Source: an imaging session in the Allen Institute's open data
# A visual cortex that rings at 4 Hz while the mouse is still, and answers pictures most strongly while it runs

In this mouse, each flashed picture set off three waves of activity in primary visual cortex. One followed the picture's appearance and one its disappearance. The third came almost 400 ms into the blank interval, when nothing had happened on the screen. Two-thirds of the recorded neurons joined this late wave, more than were clearly excited while any picture was showing. Repeated flash after flash, the three waves made a rhythm of four beats per second.

The rhythm belonged to stillness. When the mouse ran, the late wave vanished and the responses to pictures grew by about 60%. Running therefore looks like the better state for seeing. Yet the animal made 54 of its 58 correct reports from rest, the state in which its cortex rang, and during the period when it worked it did not report a single picture change while running.

## The circuit and the experiment

Primary visual cortex (V1) receives the retinal image through the thalamus. That input arrives mainly in layer 4 and the lower part of layer 3, and the neurons above combine it with feedback and with signals about the animal's state. The circuit is known to work differently in a resting and a moving animal.

The subject was a seven-month-old female whose neurons, excitatory and inhibitory alike, made the calcium indicator jGCaMP8s, tethered to ribosomes to keep it in the cell body. A two-photon microscope followed 3,226 cells in a column 400 µm wide, at eight depths from 51 to 311 µm, 10.7 times a second. Most are presumably excitatory, but types were not identified. Here "upper cells" are the 870 at 83 and 121 µm, and "deep cells" are the 699 at 271 and 311 µm. Activity is given as the percentage change in a cell's fluorescence (ΔF/F).

The mouse was in training on a change-detection task. One of eight natural images flashed for 250 ms every 750 ms, and licking when the image changed earned water. The hour held 4,804 flashes and 309 changes, and no flash was ever left out. Five minutes of grey screen came before and after, followed by ten showings of a 30-second film.

The mouse alternated between rest and slow running, in 30 complete bouts that typically lasted 26 seconds, at about 7 cm/s. It worked for roughly the first 26 minutes and then largely gave up. The bouts continued throughout, so the effects of running can be separated from those of motivation. All measurements below come from this one session; results from other work are named as such.

## 1. Most cells take part in an echo of each flash

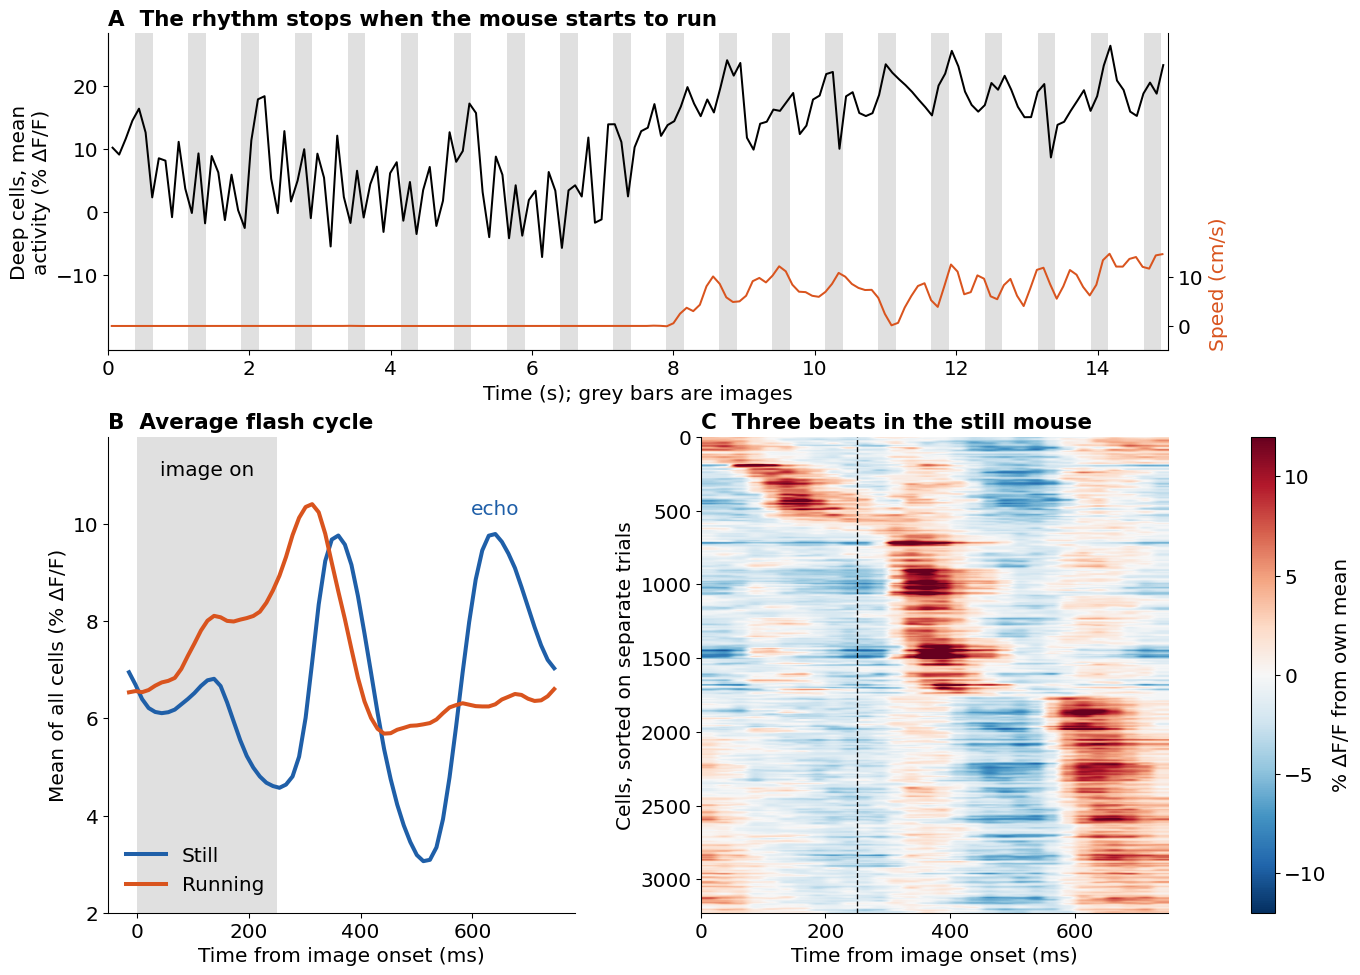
While the mouse was still, the population's activity peaked about 135, 360 and 640 ms after image onset. The first peak was the smallest and came mainly from deep cells. The second may partly answer a rise in brightness, since stray light from the screen was dimmer during every image than during the grey. Between the second and third, at about 520 ms, activity fell to its lowest point in the cycle. The rebound from that trough, called the echo here, averaged 6.0% ΔF/F across all cells. It was between 5% and 7% for each of the eight images, and it was visible on single flashes (panel A shows a clear example).

The echo was reliable in 65% of cells. By a stricter standard, which only 31% of cells met during any image, 54% echoed. Cells also had favourite beats that held across separate trials. The echo was the strongest beat for 47% of them, the wave after image offset for 28% and the wave after onset for only 10%. The rest were inconsistent. In all, 77% of cells were locked to the 4 Hz rhythm, and 93% of those kept within about 40 ms of a common phase. Onset and offset alone supply some of this locking, which about a third of cells kept during running.

Image-driven cells echoed nearly as strongly after an image that did not excite them as after one that did. Yet the echo still carried a trace of the picture. Echoing cells rebounded twice as strongly after their best image as after their worst (12% against 6%, on separate trials), and the echo alone identified the image on about 60% of flashes, where chance is one in eight. Its strength also depended on position in the column. At 234 µm it was the strongest beat for 65% of cells. Just above, at 196 µm, that was true of only 37%, and the offset wave led in 43%.

Movement and stray fluorescence do not account for it. The echo kept its full size when the wheel was motionless and when no lick occurred within 30 seconds. It remained reliable in 55% of cells after the entire signal of the surrounding tissue was subtracted.

Other work has described visually evoked oscillations of 3–5 Hz in mouse V1 (Einstein and colleagues, 2017), and similar rhythms that grow as a stimulus becomes familiar (Kissinger and colleagues, 2018). Nestvogel and McCormick (2022) tied such a rhythm to the loop between thalamus and cortex, while Gao and colleagues (2021) reproduced one in a model with strengthened connections within cortex. The likely mechanism here is a shared pause in firing followed by a rebound. My guess is that the task happens to suit this circuit: a 250 ms image is one cycle long, and the 750 ms repeat is three, so every onset and offset pushes the rhythm at the right moment.

## 2. Running removes the echo at once, and stillness restores it in two steps

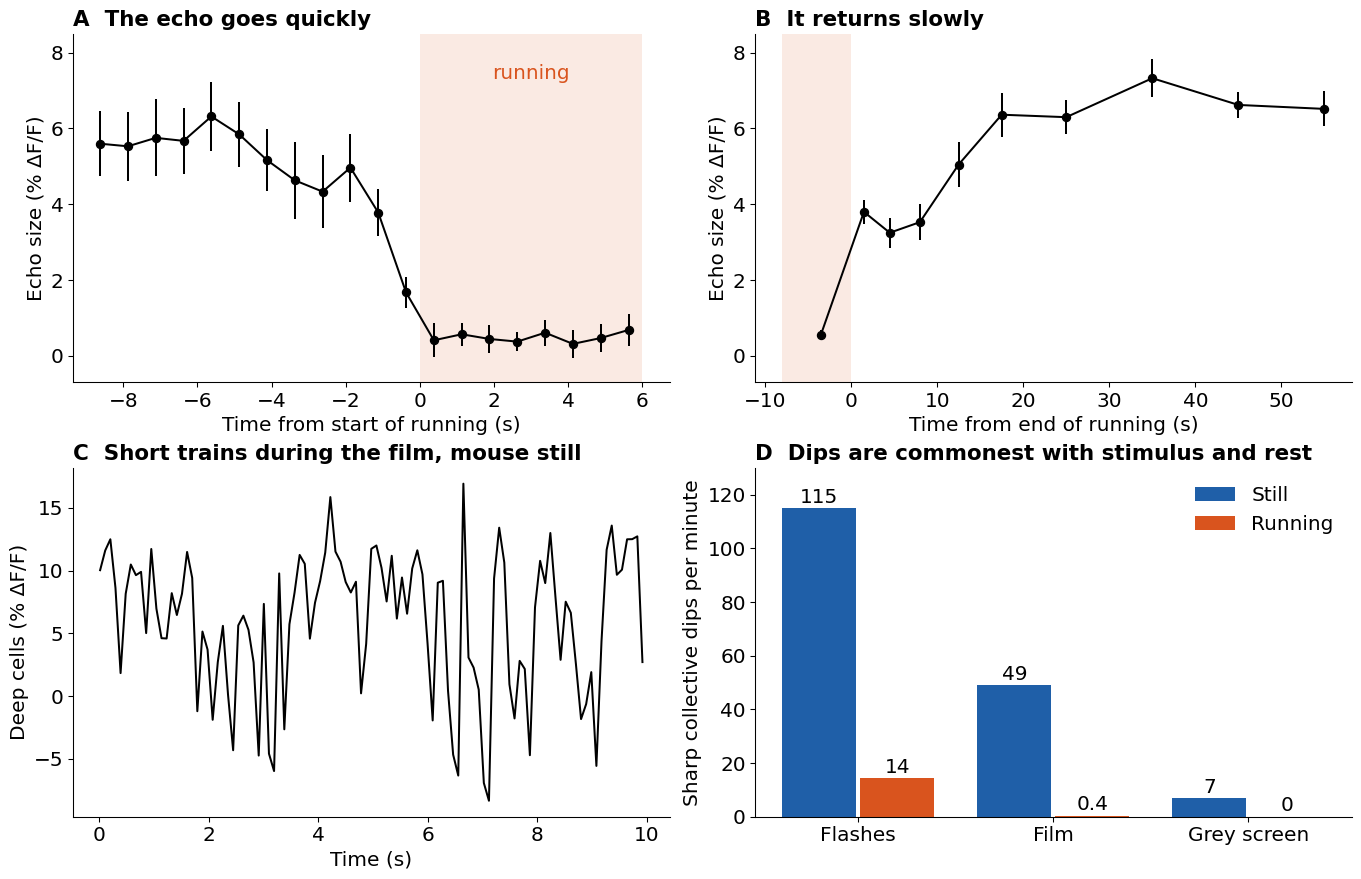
During running the echo shrank from 6.0% to 0.4%, and it fell in every one of the 30 bouts. Speed hardly mattered: a walk of 2–4 cm/s removed it almost as completely as a run above 9 cm/s. Most of the collapse took place in the last second and a half before sustained running, as the wheel began to stir. After the mouse stopped, about half of the echo was back within a few seconds. The remainder took 15 to 20 seconds.

The rhythm also depended on visual input. Sharp collective dips, meaning brief falls of at least 8% ΔF/F in the average of the deep cells, occurred 115 times a minute when the still mouse watched flashes. They occurred only 7 times a minute when it sat before a grey screen.

The film, which lacks the task's regular beat, produced 49 dips a minute in the still mouse and almost none during running. Dips that came in trains were typically 270 ms apart, close to the spacing in the task. The cells that dipped most in the film tended to be those most rhythmic under flashes (rank correlation 0.45). This suggests that the circuit supplies the tempo itself. The evidence is modest, since it rests on 139 seconds of stillness and the film produced no sharp spectral peak.

A plausible mechanism is that arousal depolarises thalamic and cortical neurons and so prevents the pause and rebound. The fast part of the recovery might reflect the end of movement-related input, and the slow part the fading of acetylcholine or noradrenaline. Neither was measured. The switch is also more complete than in some earlier studies, in which evoked oscillations persisted during movement or high arousal.

## 3. Running strengthens the image signal, but the running mouse does not use it

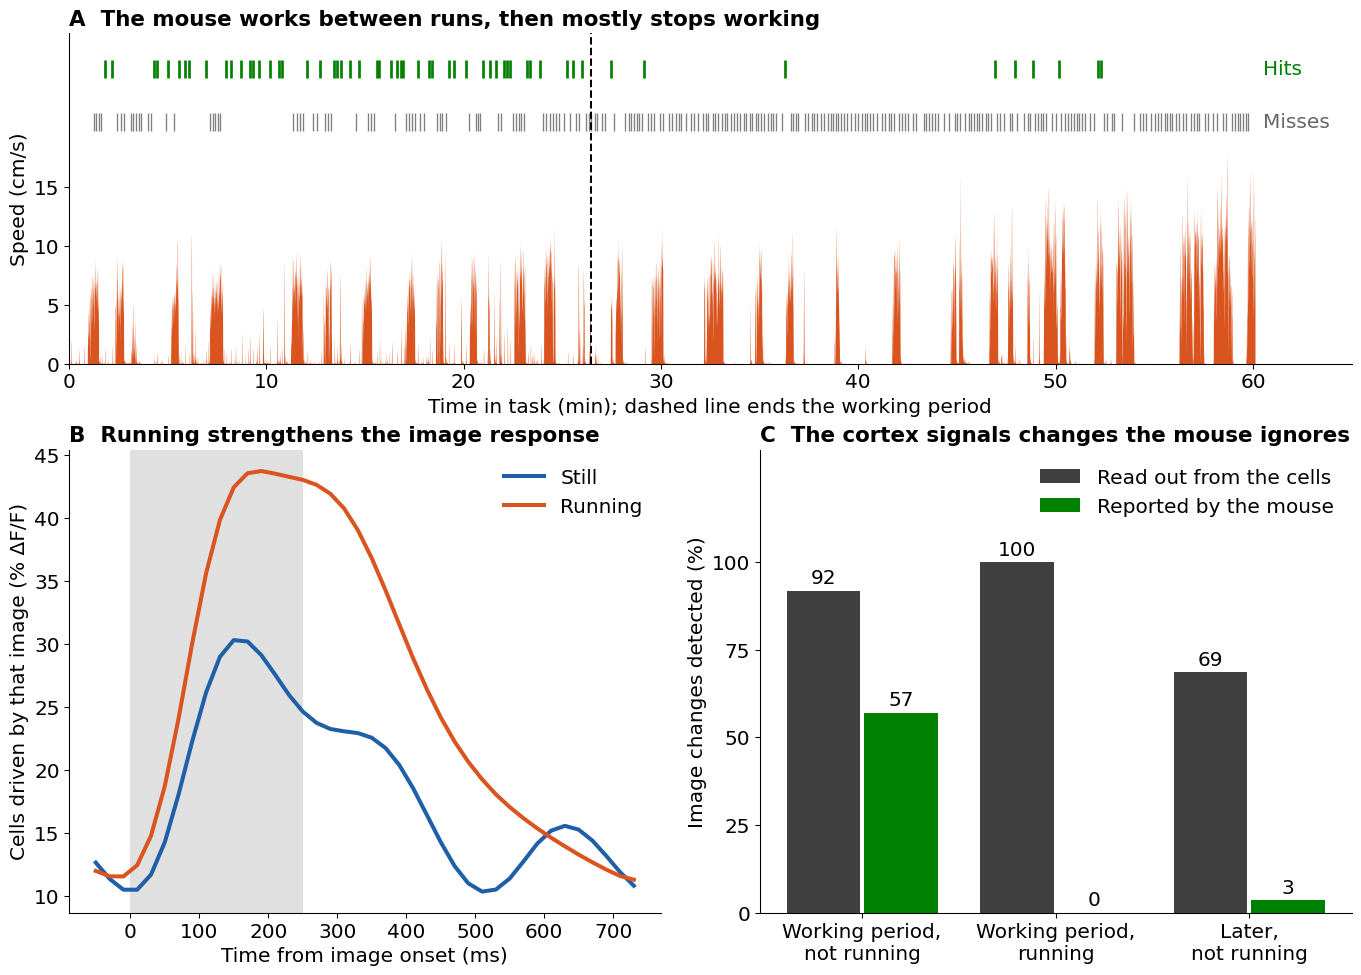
The image code was sparse. Of the 1,014 cells clearly excited by an image, 57% answered only one of the eight. The population was nevertheless unambiguous: the image could be identified from a single flash more than 99.9% of the time, on trials not used to train the readout.

Running made these responses about 1.6 times as large, and more sustained. During a repeated image, the cells it drove rose above their level at its onset by an average of 17% ΔF/F in the still mouse and 27% in the running mouse, and about three in four image-driven cells gained. At rest the response began to fall while the image was still on the screen; during running it held to the end. A random set of 100 cells identified the image on 75% of flashes at rest and on 88% during running.

A changed image evoked more activity than a repeated one, as expected from adaptation. Outside running bouts, the response fell to about half by the first repeat. During running it kept two-thirds. The rhythm's pause may be one of the things that cut responses short at rest.

Behaviour went the other way. In the working period the mouse reported 49 of 86 changes (57%) when it was not running, while starting to lick at only 8% of unchanged flashes. When running, it reported none of 31. Sliding the running record against the trials never produced such a complete separation.

The cortex had registered those changes. A readout of the cells detected all 31, although it also flagged 19% of the repeats that preceded them. Outside running it detected 92% of changes and flagged 7% of repeats. The failure therefore probably lies beyond V1, in the decision to act. In the working period the running mouse almost stopped licking altogether, as though running and working were competing activities. After it gave up, the little licking that remained was commoner during runs than at rest. It then licked at 6% of unchanged flashes while running, so its 4 hits on 44 changes in that state may have been luck.

## 4. The rhythm does not mark inattention

A slow, synchronous rhythm in a motionless animal invites the interpretation that the animal has tuned out. This session argues against that. The echo averaged 5.6% over the three flashes before a hit and 4.5% before a miss in the working period, a difference within chance, and the 4 Hz swing as a whole was, if anything, larger before hits. After the mouse gave up, its hit rate outside running fell from 57% to 3%, but the echo barely moved, from 5.8% to 6.1%.

The first response to a new image was just as steady. By 150 ms, image-driven cells had risen by 27–30% ΔF/F on hits, on misses in the working period and on late misses alike. The trials parted from about 200 ms, as the wheel began to stir on hits, which left the whole response about 20% smaller on late misses than on hits. Late misses did not differ reliably from early ones. The readout flagged fewer changes after the mouse gave up (69% against 92%), but it still ranked a change above a repeat 95% of the time, compared with 97% before.

Movement thus largely decides whether the circuit rings, while giving up left little mark on its first answer to an image. The weaker tail of the late responses could reflect lost motivation, but also the absence of a movement or an hour of adaptation, and the tissue's overall brightness sagged by about 10% for much of that period.

## 5. A lick or a twitch briefly does what running does

When the mouse licked for a changed image, the echo on that flash dropped from 5.6% to 1.7%, and it recovered over the next two or three flashes. An unanswered change only trimmed it to about 4%. Reward was not needed. On 83 occasions when the mouse licked at an unchanged image, the echo dropped from 6.1% to 2.0% and was back two flashes later. What disappeared was the trough: cells stayed active through the moment when they would normally have paused.

The lick itself was not needed either. Nine in ten mistaken licks came with a small movement of the wheel, and 48 twitches of the wheel without any lick cut the echo just as deeply, from 6.5% to 2.1%, for a single flash.

About 16% of cells became more active around the mistaken licks, and 3% less active. Of those that rose, 63% were also excited by running, compared with 26% of all cells. They were commoner among deep cells (26%) than upper cells (6%).

Brief movements and running therefore probably reach V1 through a shared signal for movement or arousal. On this view a lick or twitch delivers a pulse of it lasting about a second, and a run holds it on. Much of what distinguishes a hit from a miss late in the trial may be this signal.

## 6. Running quiets the top of the column and excites the bottom

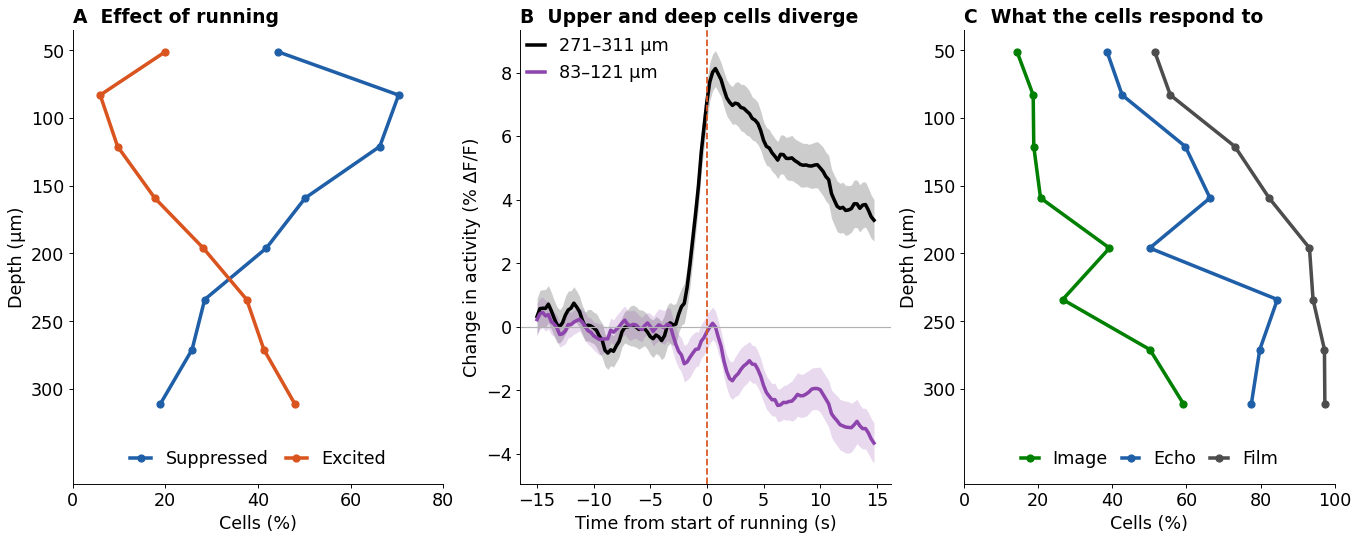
The stronger image responses during running conceal a widespread suppression. Over the task, running reliably lowered the average activity of 44% of cells and raised that of 26%. The typical suppressed cell fell to about half its resting activity, as estimated from its calcium transients, and the typical excited cell rose 2.4-fold. Each cell's effect was stable between the working period and the rest of the hour (correlation 0.87).

The balance reversed with depth. Among upper cells, 68% were suppressed and 8% excited, although the few cells above them, at 51 µm, were more mixed. Among deep cells, 22% were suppressed and 44% excited. The crossover lay between 196 and 234 µm, and deep cells gained relative to upper cells in all 30 bouts. The time courses differed too. Deep cells surged as running began and then relaxed, whereas upper cells sank gradually over 10 to 15 seconds.

The gradient is not simply a result of deep cells being more visual. Among cells that no image drove, running suppressed 71% of the upper and 24% of the deep ones. Movement of the brain or darkening by blood is also an unlikely cause, because the gradient appeared in the cells' brief calcium transients too, and cells kept their signs when the surrounding fluorescence was removed.

Suppression was not a fixed property, however. The suppressed group also halved its activity during running on the grey screen, but in the five bouts during the film the effect disappeared, and upper cells as a whole became about 1.5 times as active when the mouse ran. The excitation of deep cells, in turn, was weak or absent on the grey screen. Other work has likewise found that the effect of locomotion depends on visual context (Pakan and colleagues, 2016).

One explanation is that running increases both visual drive and inhibition. Deep cells, nearer the thalamic input, would gain more than they lose. Upper cells would lose unless the stimulus suited them, as a varied film is more likely to do than eight still pictures. This is a hypothesis, since inhibitory cells were not identified.

## 7. Few cells respond to nothing, and they lie near the surface

Judged by excitation during the eight images alone, 69% of cells would be called undriven. Clear image responses occurred in 19% of upper cells and 55% of deep cells. O'Herron and colleagues (2020) found a similar rise with depth using gratings in anaesthetised mice.

Most of the undriven cells were visual after all. The film evoked a response that repeated above chance in 81% of them, and 65% joined the echo. Across the whole population, 84% followed the film, including 97% of deep cells. Many of these responses were weak: only 42% of all cells reached a correlation of 0.2 between showings.

Just 181 cells (5.6%) showed no image response, no preference among images and no film response. Only 99 (3.1%) also stayed out of the rhythm. These made up 14% of cells at 83 µm and no more than 1% at any depth from 196 µm down. They were dimmer than other cells and about a fifth as active, so weak responses could have been missed. Running suppressed 74% of them, as it did most of their neighbours.

Silence in this column therefore mostly reflects a narrow choice of stimuli. The remaining superficial cells may need features that were never shown, or may be driven mainly by inputs that report the animal's state.

## What remains open

No pupil or eye measurements were available, so arousal is inferred from running and licking, and eye movements could contribute to the differences between states. Depths are distances below the surface, without confirmed layer boundaries. The imaging rate is only just sufficient for a 4 Hz rhythm, and calcium peaks lag the underlying spikes.

The main uncertainty is whether the echo is purely a rebound from the last image or partly a learned anticipation of the next. Its presence from the third flash of the session, and the similar dips during the film, fit a rebound, but this mouse had already been trained. Changing the interval between flashes would decide the matter. A rebound should stay about 390 ms behind the image's disappearance, while an anticipation should move with the next image.

